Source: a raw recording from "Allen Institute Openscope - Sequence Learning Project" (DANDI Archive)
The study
Head-fixed mice on a running wheel passively watch three 2 s greyscale natural movie clips (A, B, C) while two-photon microscopy images four visual cortical areas at two depths each. Random-order sessions come before and after training sessions, in which A-B-C repeats for 50 min, followed by 20 min of random order.

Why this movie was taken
It is one of many recordings made to follow activity across areas and training; this excerpt was not chosen for its content. It shows repeats 421-431 of 500, 42 min into a session with two earlier training sessions on record. Awake male mouse 695164 (143 days, Cux2-CreERT2;Camk2a-tTA;Ai93) expresses GCaMP6f in upper-layer excitatory neurons, brighter when a cell fires. Single plane, anteromedial visual cortex (AM), 245 µm deep. Left: fluorescence, fixed contrast. Right: same field as dF/F against each pixel's median in this clip, black 0% to white +27%, more smoothed, dim pixels damped; flickering speckle is noise. 142 frames, 0-59.32 s, about 0.42 s apart, each averaging 4 raw frames; 1.21 µm per pixel. Clips run back to back: A starts at 0.8 s, B at 2.8 s, C at 4.8 s, then cycling about every 6 s. Running speed is about 0 throughout (one 3 s bin, 39-42 s, averages 1 cm/s). Motion-corrected by the authors; bleaching uncorrected. Slow changes shift the dF/F baseline; orientation may be rotated or mirrored.

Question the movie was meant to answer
Does fluorescence in this AM field change over time, where, and does any change relate to the clips or their fixed order?

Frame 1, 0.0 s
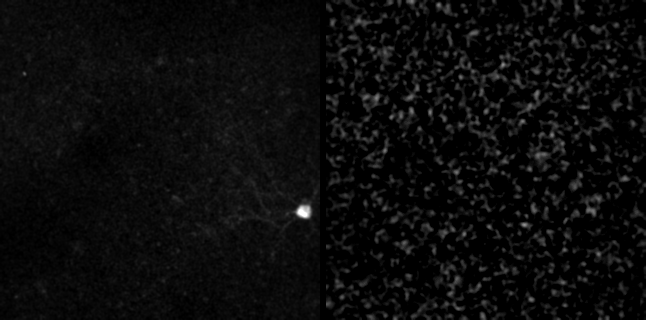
The field lies in upper-layer anteromedial visual cortex, a higher visual area where excitatory neurons receive input from primary visual cortex, other cortical areas and thalamus. When one of these Cux2-lineage neurons fires, calcium enters through voltage-gated channels and binds GCaMP6f, which brightens within about a tenth of a second and fades over several tenths, so each frame here blends any spikes within it. The experiment asks whether these cells follow particular clips and whether, after thousands of A-B-C repeats, the fixed order itself shapes firing, for example through anticipation or a weakened response to the predictable.

At this moment clip C is in its second half and the mouse is still. One neuron stands out, its soma far brighter than anything else and its thin dendrites traceable into the surrounding neuropil, while other somata barely emerge from a dim background. That cell is not elevated in dF/F, so it sits near its own median: its brightness probably reflects heavy indicator expression or persistently high calcium rather than a burst now. Elsewhere the dF/F shows only speckle, with no convincing active cell or neuropil wave. The population looks quiet, although sparse firing or single spikes in dim cells could go undetected.

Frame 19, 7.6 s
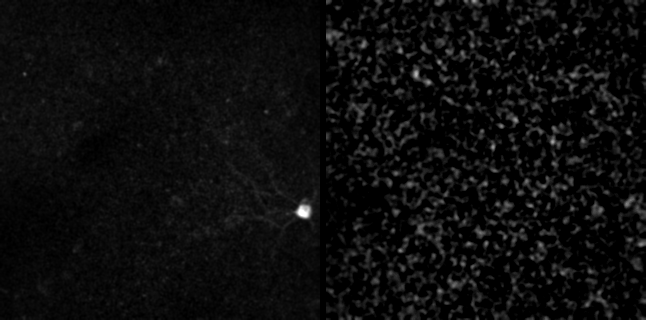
Individual neurons fire in brief, separate bouts while most of the field stays silent, the sparse activity typical of upper-layer cortex. A dimmer soma abutting the very bright neuron starts to brighten as clip A begins at 0.8 s, peaks at 1.3 s and stays elevated through all of A to 2.9 s, just into B, a train of spikes rather than a single burst. It is back to baseline by 3.8 s, then active again from 4.6 s, peaking at 5.5 s almost as strongly. The bright neuron itself stays near its median, so its brightness again probably reflects its indicator load or resting calcium. A distant soma is active at 2.5 s, late in A, and gone by 3.8 s.

Another soma, above the bright pair, leads the second bout. It rises at 4.2 s, late in B, is strongest at 4.6–5.5 s and is fading at 6.3 s, as expected when spiking stops and calcium is cleared. Its onset before C means that C cannot have started it. At 7.6 s, 0.8 s into the next A, the abutting soma is quiet, so its first bout is not simply repeated by A; a weak spot elsewhere is uncertain. One cycle cannot separate clip responses from spontaneous firing.

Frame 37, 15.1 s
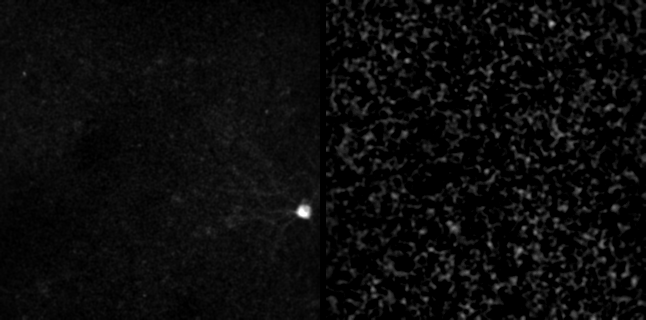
Two neighbouring cells fire again around clip C, the first hint of clip-locked activity in this field. The soma abutting the bright neuron and the one above the pair, the same place as before, are silent at 10.1 s, mid B. The upper soma leads, faint at 10.5 s, still in B, and strongest at 10.9 s as C begins. The abutting soma jumps to strong at 11.4 s, 0.6 s into C, when the upper one is already declining. Both are weaker at 12.6 s; the upper one is at baseline by 13.0 s, while the abutting one clears only by 13.9 s, in A. Both were also active around the previous C, again with the upper cell first, so shared drive is plausible, but two cycles cannot exclude chance co-firing or separate a response to C from its place in the sequence. The abutting cell's first A bout does not recur in the next two A clips.

Other firing is more isolated. A soma cut off by the field's edge flares around 10.1 s and is gone by 11.4 s. At 8.8 s, as A gives way to B, short aligned segments brighten together and persist to 9.3 s, probably parts of one neurite, while a small separate spot is active from 8.4 to 9.7 s. By 15.1 s, early B, the field is quiet; the bright neuron never leaves its median.

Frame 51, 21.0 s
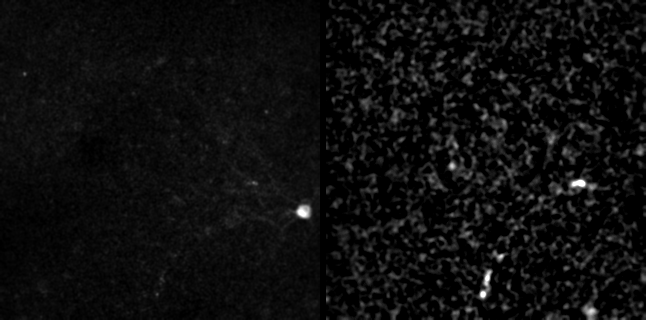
The two cells that seemed tied to clip C do not repeat: the soma abutting the bright neuron and the one above it stay at baseline throughout this C, weakening the hint of reliable locking.

Other cells take turns. At 16.0 s, mid B, a soma among the bright neuron's dendrites brightens with two smaller, separate spots. By 16.4 s that soma is silent again, while one of the spots, farther up among the outer dendrites, has grown to a soma-sized patch; both spots are only faint by 17.2 s. These are probably short spike bursts in different cells, one following the other within about half a second. A different spot rises at 20.2 s, in A, and is fading at 21.0 s.

By 21.0 s, just into B, calcium has risen in thin processes: a short streak beside the bright neuron's dendrites and a beaded, aligned chain far from it. The chain is already faint at 20.6 s, late in A, so B did not start it. These are probably dendrites or axons carrying spikes or local calcium events from cells outside the plane, although a slight axial shift could also reveal them. Neurite-like signals appeared near the A–B boundary at 8.8 s, but in another place, and none is evident at 15.1 s, so clip locking is unproven.

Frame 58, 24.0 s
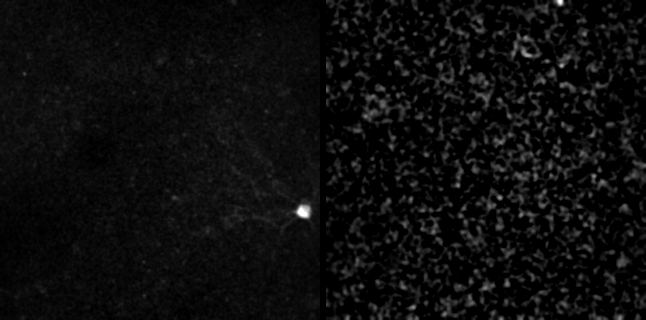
The thin processes stay loaded with calcium through most of B, then recover together. The streak and the beaded chain remain strong from 21.0 to 21.9 s and are weaker at 22.3 s; by 22.7 s only a faint piece of the chain is left, and both are at baseline by 23.1 s, early in C. That plateau and decay fit a spike train lasting several tenths of a second or longer, followed by calcium clearance. Their shared time course suggests branches of one out-of-plane cell or co-active cells. The unchanged bright neuron argues against a large axial shift, but not a small one.

Other structures then become active in C. By 23.6 s a structure cut off by the field's edge, probably a soma, brightens and remains elevated at 24.0 s. Nearby, faint spots and a hooked segment light up in the same places as the aligned segments at 8.8–9.3 s, so the same neurite probably carries calcium again, this time in C rather than early B. The pair active around the first two C clips stays at baseline 0.3 to 1.2 s into this one, so reliable C locking now looks less likely.

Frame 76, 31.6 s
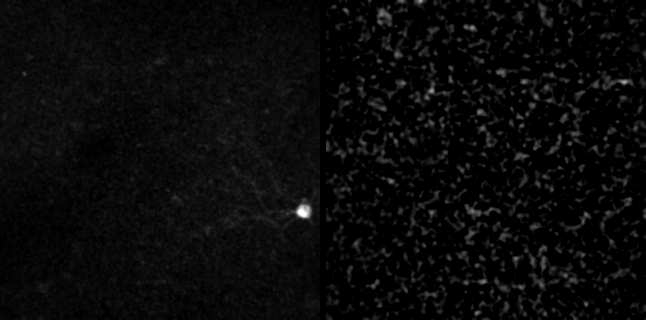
Activity falls back to a very sparse state, and the only signals come from thin processes, not somata. The edge-cut structure active in C is at baseline by 24.4 s, and the nearby neurite fades by 25.2 s, early in A. A faint spot on another thin process appears by 26.5 s, late in A, and becomes a short streak at 27.8 s, mid B. The streak is gone at 29.0 and 30.3 s, then returns more weakly in the same place at 31.6 s, 0.8 s into the next A. At 30.7 s, in the last moments of C, the three aligned segments seen at 8.8–9.3 s and again near 24 s flare together for one frame. Calcium is probably entering neurites of out-of-plane neurons in separate bouts, though small axial shifts could also reveal them. These bouts fall at different points in the sequence, so they do not suggest clip locking.

The pair active around the first two C clips is silent throughout this one, the third C in a row without a response, so their early co-firing looks more like chance or a passing state. At 31.6 s, weak patches near the field's edge barely exceed noise.

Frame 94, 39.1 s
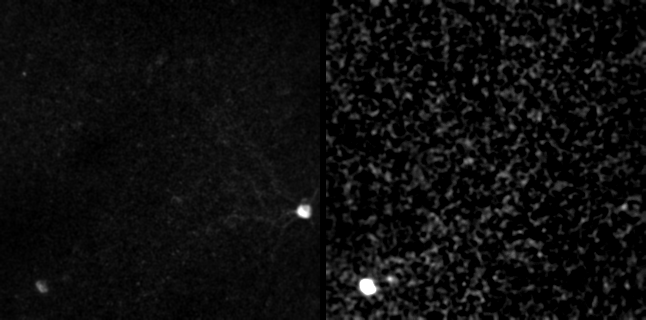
Single neurons again take turns in short bouts. A soma far from the bright neuron, faint at 32.0 s, fires strongly at 32.4 s, late in A, is fading at 32.8 s and is gone by 33.2 s; the field is then quiet to 34.9 s. A soma among the bright neuron's dendrites fires strongly at 35.3 s, 0.5 s into C, and is silent by 36.2 s; it lies where a cell fired at 16.0 s, which puts its two bouts in different clips.

At 36.6 s, late in C, the soma abutting the bright neuron, its earlier partner above it and a small soma near the far edge brighten in the same frame. The abutting cell is strongest at 37.0 s, after A has begun, and all three are gone by 37.9 s. This partly revives the C hint, but the pair was silent early in this C and skipped the three before it, so any drive looks unreliable and variable in timing.

At 38.7 s, in the last moments of A, a previously silent soma far from the bright neuron jumps from baseline to strong firing, and at 39.1 s it is still strong, with a small neighbouring spot, perhaps its dendrite. Its onset therefore precedes B.

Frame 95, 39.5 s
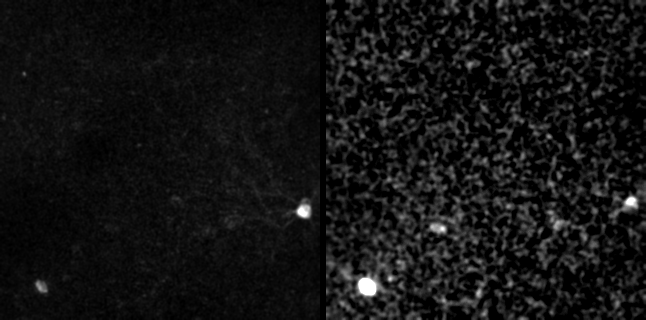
Several neurons are now active together instead of taking turns. The distant soma that began firing at the end of A is brighter still at 39.5 s, 0.7 s into B, consistent with continued spiking that adds calcium faster than it is cleared. Within the same 0.4 s, the soma abutting the bright neuron rises from baseline, and weaker patches appear mid-field, among the bright neuron's dendrites and close to the field's edge; they are probably dim somata firing weakly. The bright neuron itself shows no matching rise.

The whole field also brightens by about 2%, the largest such step so far, which could be a weak, widespread neuropil response. The near-coincidence could reflect shared input or a brief rise in arousal, since the only bin with any running, 39–42 s, includes this moment, although the distant soma started before it. Movement could also shift the focal plane, so the faint patches may be partly axial shift. The abutting soma's strong, local rise is more convincingly calcium. That cell has now been active in A, B and C, which further weakens the idea that it is driven by C.

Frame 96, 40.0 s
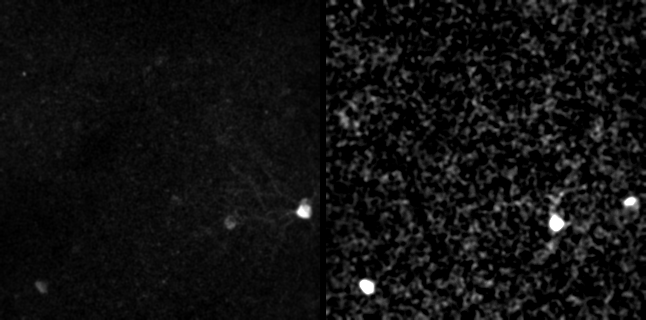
A soma among the bright neuron's dendrites moves from a weak start to strong firing, so the loose cluster of active cells persists while its members change. Its faint patch at 39.5 s has become a full soma within one frame, now visible in raw fluorescence, with small spots above and below that are probably its proximal dendrites carrying calcium. That makes real firing more likely than the axial shift I considered for this patch.

The abutting soma stays elevated. The distant soma is dimmer in raw fluorescence and its small neighbouring spot is gone, as expected when spiking slows and calcium is cleared. The mid-field patch vanishes in one frame, which fits a very brief event or slight movement.

This is 1.2 s into B, and a soma in the same place was active at the same point of B at 16.0 s. Its silence in the three Bs between, and its bout in C at 35.3 s, argue against reliable locking.

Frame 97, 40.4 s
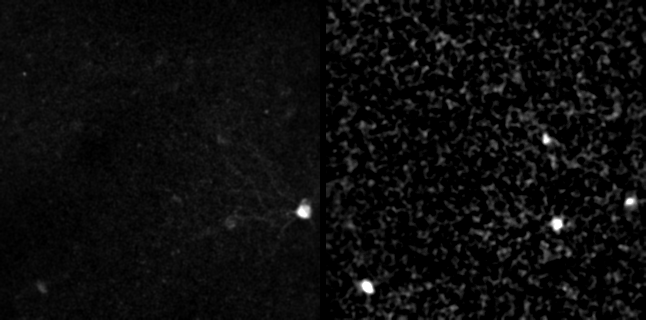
The firing that lit the soma among the bright neuron's dendrites has probably slowed or stopped. Its raw fluorescence falls and its dF/F patch shrinks within 0.4 s, about as fast as GCaMP6f reports falling calcium. The spots above and below it fade to noise while the soma stays elevated. If they are its dendrites, this fits thin processes clearing calcium faster because of their high surface-to-volume ratio.

The distant soma also dims in raw fluorescence, though its dF/F remains saturated, and the abutting soma weakens slightly, so all three earlier cells seem to be past their peak. Meanwhile a small structure farther up, near the outer reach of the bright neuron's dendrites, brightens within one frame, probably part of a dim soma or a dendritic segment.

This structure was also active at 16.4 s, one frame after the same lower soma fired and at the same point of B, so the two have now lit up in the same order at the same phase, 1.2 and 1.6 s into the clip. Neither did so in the three Bs between. This could be occasional recruitment of a linked pair by B, or coincidence; two cases cannot decide.

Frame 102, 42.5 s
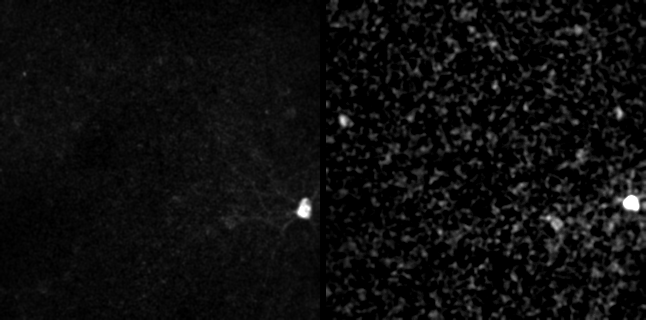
The soma abutting the bright neuron fires a new, stronger bout as C unfolds, while the earlier cluster breaks up. It is nearly at baseline at 40.8 and 41.2 s, then climbs through 41.7 and 42.1 s to a surge at 42.5 s, more than double its resting fluorescence, that rivals the bright neuron beside it. This stepwise rise fits continued spiking that adds calcium faster than it is cleared.

By 41.2 s the distant soma has faded. The partner above the pair flares first, at 40.8 s as C begins, is gone by 41.2 s and is weakly back at 42.5 s. The cell near the far edge that joined the pair at 36.6 s also brightens by 42.1 s.

The soma among the dendrites falls from near saturation to baseline between 40.4 and 40.8 s, fast even for GCaMP6f, so axial movement may have contributed; by 42.1 s it is active again, more weakly. The haze around the pair at 42.5 s could be active neuropil, spillover or movement.

This revives the C association for the abutting cell, but its onset varies, it has skipped other Cs, and arousal remains an alternative.

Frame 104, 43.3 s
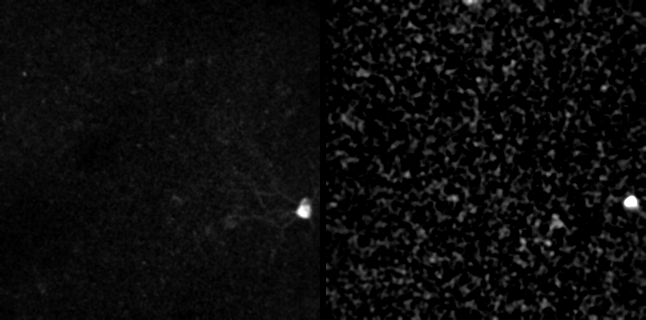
The abutting cell's bout passes its peak as clip C gives way to A, and its co-active partners drop out faster. Its soma is still strongly loaded at 42.9 s, about 0.1 s into A. By 43.3 s it has dimmed clearly in raw fluorescence beside the steady bright neuron, though its dF/F remains saturated over a smaller area. Spiking has probably slowed, leaving calcium to be cleared from a large load.

The dim partner above stays weakly active at 42.9 s and is gone at 43.3 s; the far-edge cell fades over the same two frames. The soma among the bright neuron's dendrites, weakly active since 42.1 s, is brighter at 42.9 s and weaker but still elevated at 43.3 s, probably a run of small bursts. By 43.3 s a structure cut off by the field's edge starts to brighten.

The haze around the pair is gone by 42.9 s, while the soma stays bright, so spillover alone is unlikely; brief neuropil activity or movement fits better. The pair has now co-fired late in two consecutive Cs, but this bout began earlier and outlasts C, so shared drive remains unproven.

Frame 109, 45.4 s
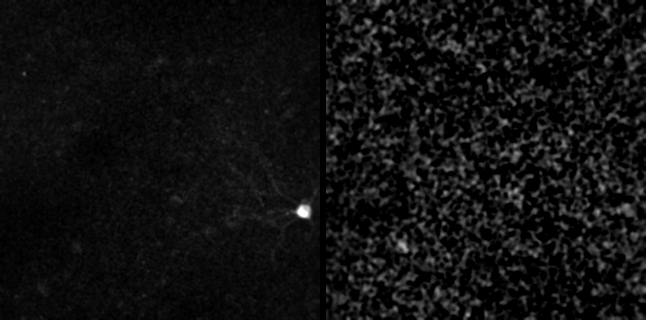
The abutting cell now clears its calcium load, while other neurons fire one after another without it. Its soma shrinks from saturation at 43.3 s to a weak patch by 44.2 s and is nearly at baseline by 44.6 s, a decay over about a second that fits spiking having stopped.

During this fall, the soma among the bright neuron's dendrites, only faint at 43.3 s, flares again at 43.8 s and is gone by 44.2 s, and the edge-cut structure drops out over the same step. The dim partner above rises at 44.2 s and fades by 45.0 s, so it fires without any new rise in the abutting cell.

A distant soma then fires at 44.6 s, late in A, stays strong at 45.0 s and is fading at 45.4 s, 0.6 s into B. It is not the cell that fired around the previous A–B boundary, which lies closer to the field's edge. It sits where a soma fired at 2.5 s, also late in A, so its two bouts share a clip phase, but it was silent at the six A–B boundaries between. Coincidence is as likely as an unreliable response to A.

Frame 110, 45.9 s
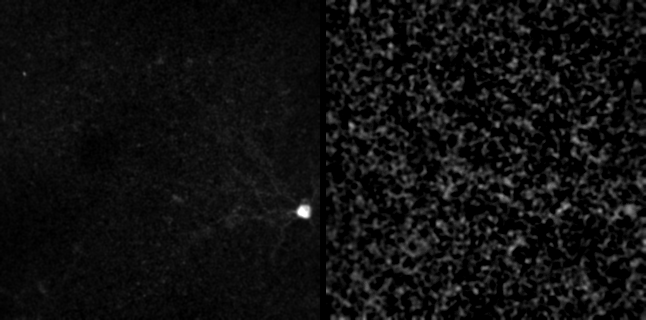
The population returns to near silence as the last active cell finishes clearing its calcium. The distant soma that fired around the A–B boundary, still weakly elevated at 45.4 s, can no longer be told from speckle in dF/F at 45.9 s and is also dimmer in raw fluorescence. Having been strong at 45.0 s, it fell within about a second, which fits a short spike burst that ended early in B, with pumps and buffers then restoring resting calcium.

No other cell convincingly takes over: a weak patch below the bright neuron's dendrites barely exceeds noise, and the abutting soma shows no new bout. At about 1.1 s into B, this quiet contrasts with the same phase of the previous cycle, when several somata were active. The clip's content alone therefore does not reliably recruit that group, and a passing state such as arousal remains a plausible cause of the earlier cluster.

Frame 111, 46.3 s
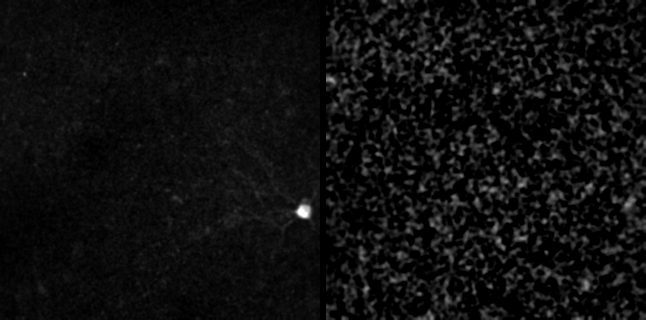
The population stays nearly silent through mid B, with no process and no distant soma rising convincingly above the speckle. The weak patch below the bright neuron's dendrites at 45.9 s has not persisted, so it was probably noise rather than the start of a bout. The distant soma does not re-emerge, which supports the view that its burst around the A–B boundary has ended and its calcium is back near rest. The abutting soma carries a weak patch, about 9% above its median after 2–4% in the previous frames, which could be the faint start of firing or noise. A faint spot at the field's edge is too small and brief to call. The bright neuron remains near its median.

At about 1.5 s into B, the same phase one cycle earlier still had several elevated somata. This second quiet frame strengthens the case that B does not recruit that group on every repeat. It does not show that the cells receive no input, since subthreshold drive and isolated spikes in dim cells could go undetected here.

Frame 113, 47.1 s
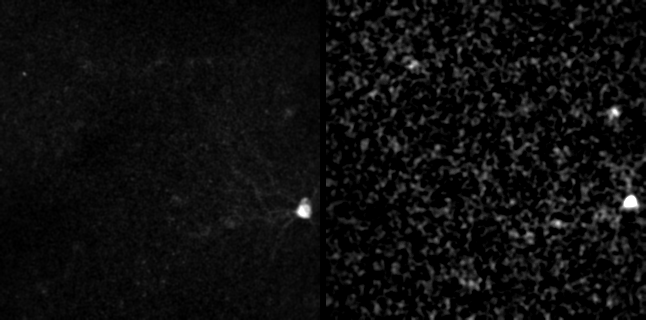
The soma abutting the bright neuron and the dim soma above it fire together again as B gives way to C. The abutting cell climbs from a weak patch at 46.3 s, through a modest rise at 46.7 s, to saturation at 47.1 s, 0.3 s into C, and now stands out in raw fluorescence. The partner is already elevated at 46.7 s and more compact and brighter at 47.1 s.

This is the third consecutive C with co-firing, now without running, which strengthens the C association and weakens running as its cause, though other arousal changes remain possible. Both cells begin to rise before C starts, the abutting one about half a second before, so C cannot be what starts the bout. Late-B drive, anticipation or spontaneous firing could, and C may only add to it.

A faint stem above the abutting soma may be its dendrite. The bright neuron's branches keep their contrast, so axial movement is an unlikely cause of this large somatic surge.

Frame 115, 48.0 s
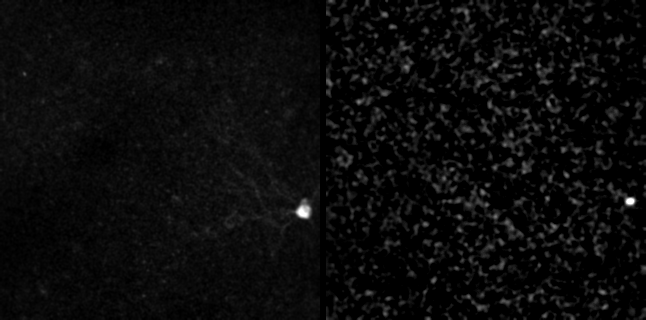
The abutting cell passes its peak midway through clip C, while its co-active neighbours drop out sooner. Its soma is strongest at 47.5 s, about twice its resting fluorescence, then dims in raw fluorescence and shrinks to a small but still saturated core by 48.0 s, 1.2 s into C. Spiking has probably slowed, with calcium now being cleared. The dim partner is already weak at 47.5 s and at baseline by 48.0 s, so the two cells overlap without sharing a time course. This fits common input that each cell follows differently, or separate drives.

A soma among the bright neuron's dendrites, barely elevated at 47.1 s, flares at 47.5 s with a ring of cytoplasmic GCaMP6f, then falls to baseline within one frame. A very short burst is plausible, and the bright neuron's branches keep their contrast across these frames, which makes axial movement a less likely cause. The same soma has now fired in B, C and A, so no single clip drives it.

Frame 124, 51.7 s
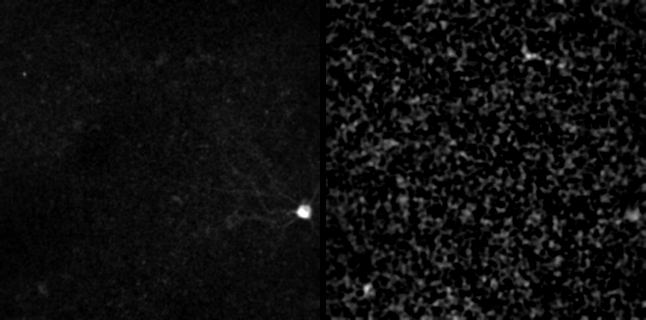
The abutting cell clears its calcium by the end of C, but it and the dim partner above it then become weakly active together outside C. The abutting soma, saturated at 48.0 s, is at baseline by 48.8 s, as A begins. By 50.5 s, late in A, both are modestly elevated. The upper soma is weaker at 51.3 s and gone by 51.7 s. This supports some shared drive but weakens the C association, though these events are far smaller than the recent C bouts.

By 51.7 s the abutting soma is back at baseline and a weak patch lies on the bright neuron instead, about 10% above its median and among its largest excursions so far. Slight movement or a small calcium rise in that neuron could cause it.

Elsewhere, a distant soma and a short streak are clearly elevated at 51.7 s, 0.9 s into B; the streak was faintly visible at 51.3 s. The soma lies where one fired from 38.7 to 40.8 s, around an A–B boundary, but it was silent at the next one, so any shared timing is loose. The streak lies on the neurite that carried calcium at 8.8–9.3, 24 and 30.7 s.

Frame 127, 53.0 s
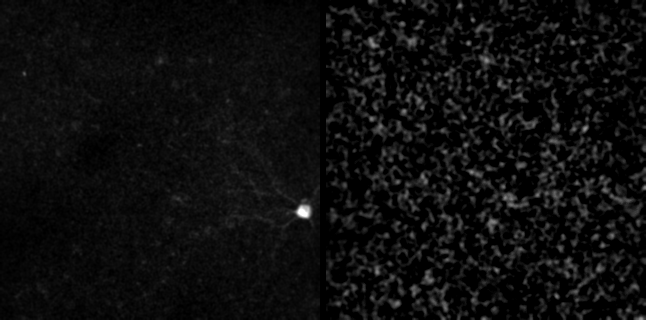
A thin process carries a calcium event through most of clip B, then recovers by the start of C. The streak, elevated at 51.7 s, is joined at 52.2 s by two aligned beads that were only weak before, and a faint line is traceable there in raw fluorescence. By 52.6 s the streak has shrunk to a spot and only the farther bead stays strong; at 53.0 s just a weak trace of the streak remains. The alignment and shared timing suggest swellings on one neurite of an out-of-plane cell, though axial shift could affect which parts show. The uneven fading need not mean spread along the neurite: spikes travel much faster than these frames.

The same segments, spread over about 40 µm, lit up together in B at 8.8–9.3 s, but also in C near 24 and 30.7 s, so B is at most a preference. The chain active in B at 21.0 s lies elsewhere and is a different process.

The distant soma drops to baseline by 52.2 s, suggesting a short burst. At 53.0 s, 0.2 s into C, the abutting cell and its partner are quiet, without the run-up seen before the previous C.

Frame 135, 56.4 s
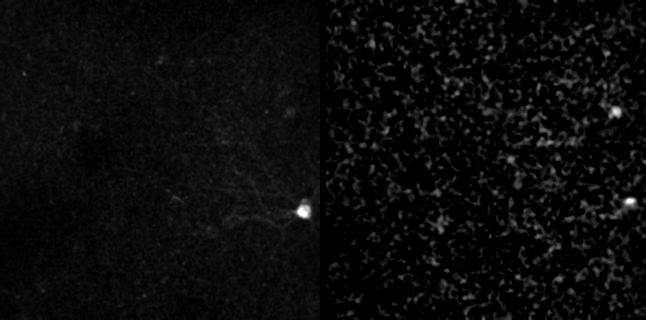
The abutting cell and its partner above fire together again, but late in A after staying silent through C. Neither rises above the speckle from 53.0 to 54.7 s, ending the run of three C clips with co-firing that resisted chance as an explanation. Both are still quiet at 56.0 s, then strongly elevated by 56.4 s, 1.6 s into A, and the upper soma emerges in raw fluorescence. This rapid rise fits a brief spike burst in each cell.

Their weaker co-firing at 50.5 s was also late in A, but two repeats do not establish a new preference. Shared input or a common network state now seems better supported than reliable C drive. The bright neuron and its branches look the same before and after this step, which argues against axial movement as its cause.

Earlier, a distant small soma or neurite flares at 53.4 s, 0.6 s into C, and is gone by 54.3 s; the field otherwise stays quiet.

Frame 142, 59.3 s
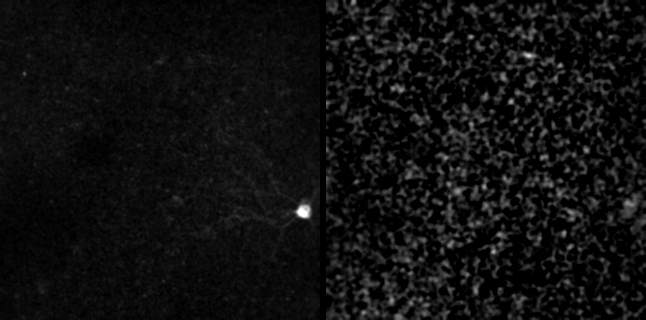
The abutting soma and its partner above strengthen their joint bout across the A–B boundary, then recover at different rates. Both peak near 56.8 s, around B onset, when a short stem from the abutting soma may be a calcium-loaded dendrite. The upper soma is already shrinking at 57.2 s while the abutting one stays saturated; by 58.1 s the abutting cell is only weakly elevated, and by 58.5 s it is at baseline. Longer spiking or a larger calcium load could explain the lag.

From 57.6 s, 0.8 s into B, the neurite active in the previous B brightens again in the same aligned segments. It is strongest at 58.1 s, one faint spot remains at 58.5 s, and that spot reappears at 59.3 s, in C. Its strongest bouts, at 8.8–9.3, 51.7–52.6 and 57.6–58.1 s, all fall in B, but it skipped most Bs and also lit up in C near 24 and 30.7 s, so tuning to B is only a hint.

At 59.3 s the abutting cell shows just a weak, diffuse rise and its partner none. Across the excerpt, the pair's repeated co-firing is clearer than any link to clip or order; testing that link needs many more repeats and the random-order sessions.

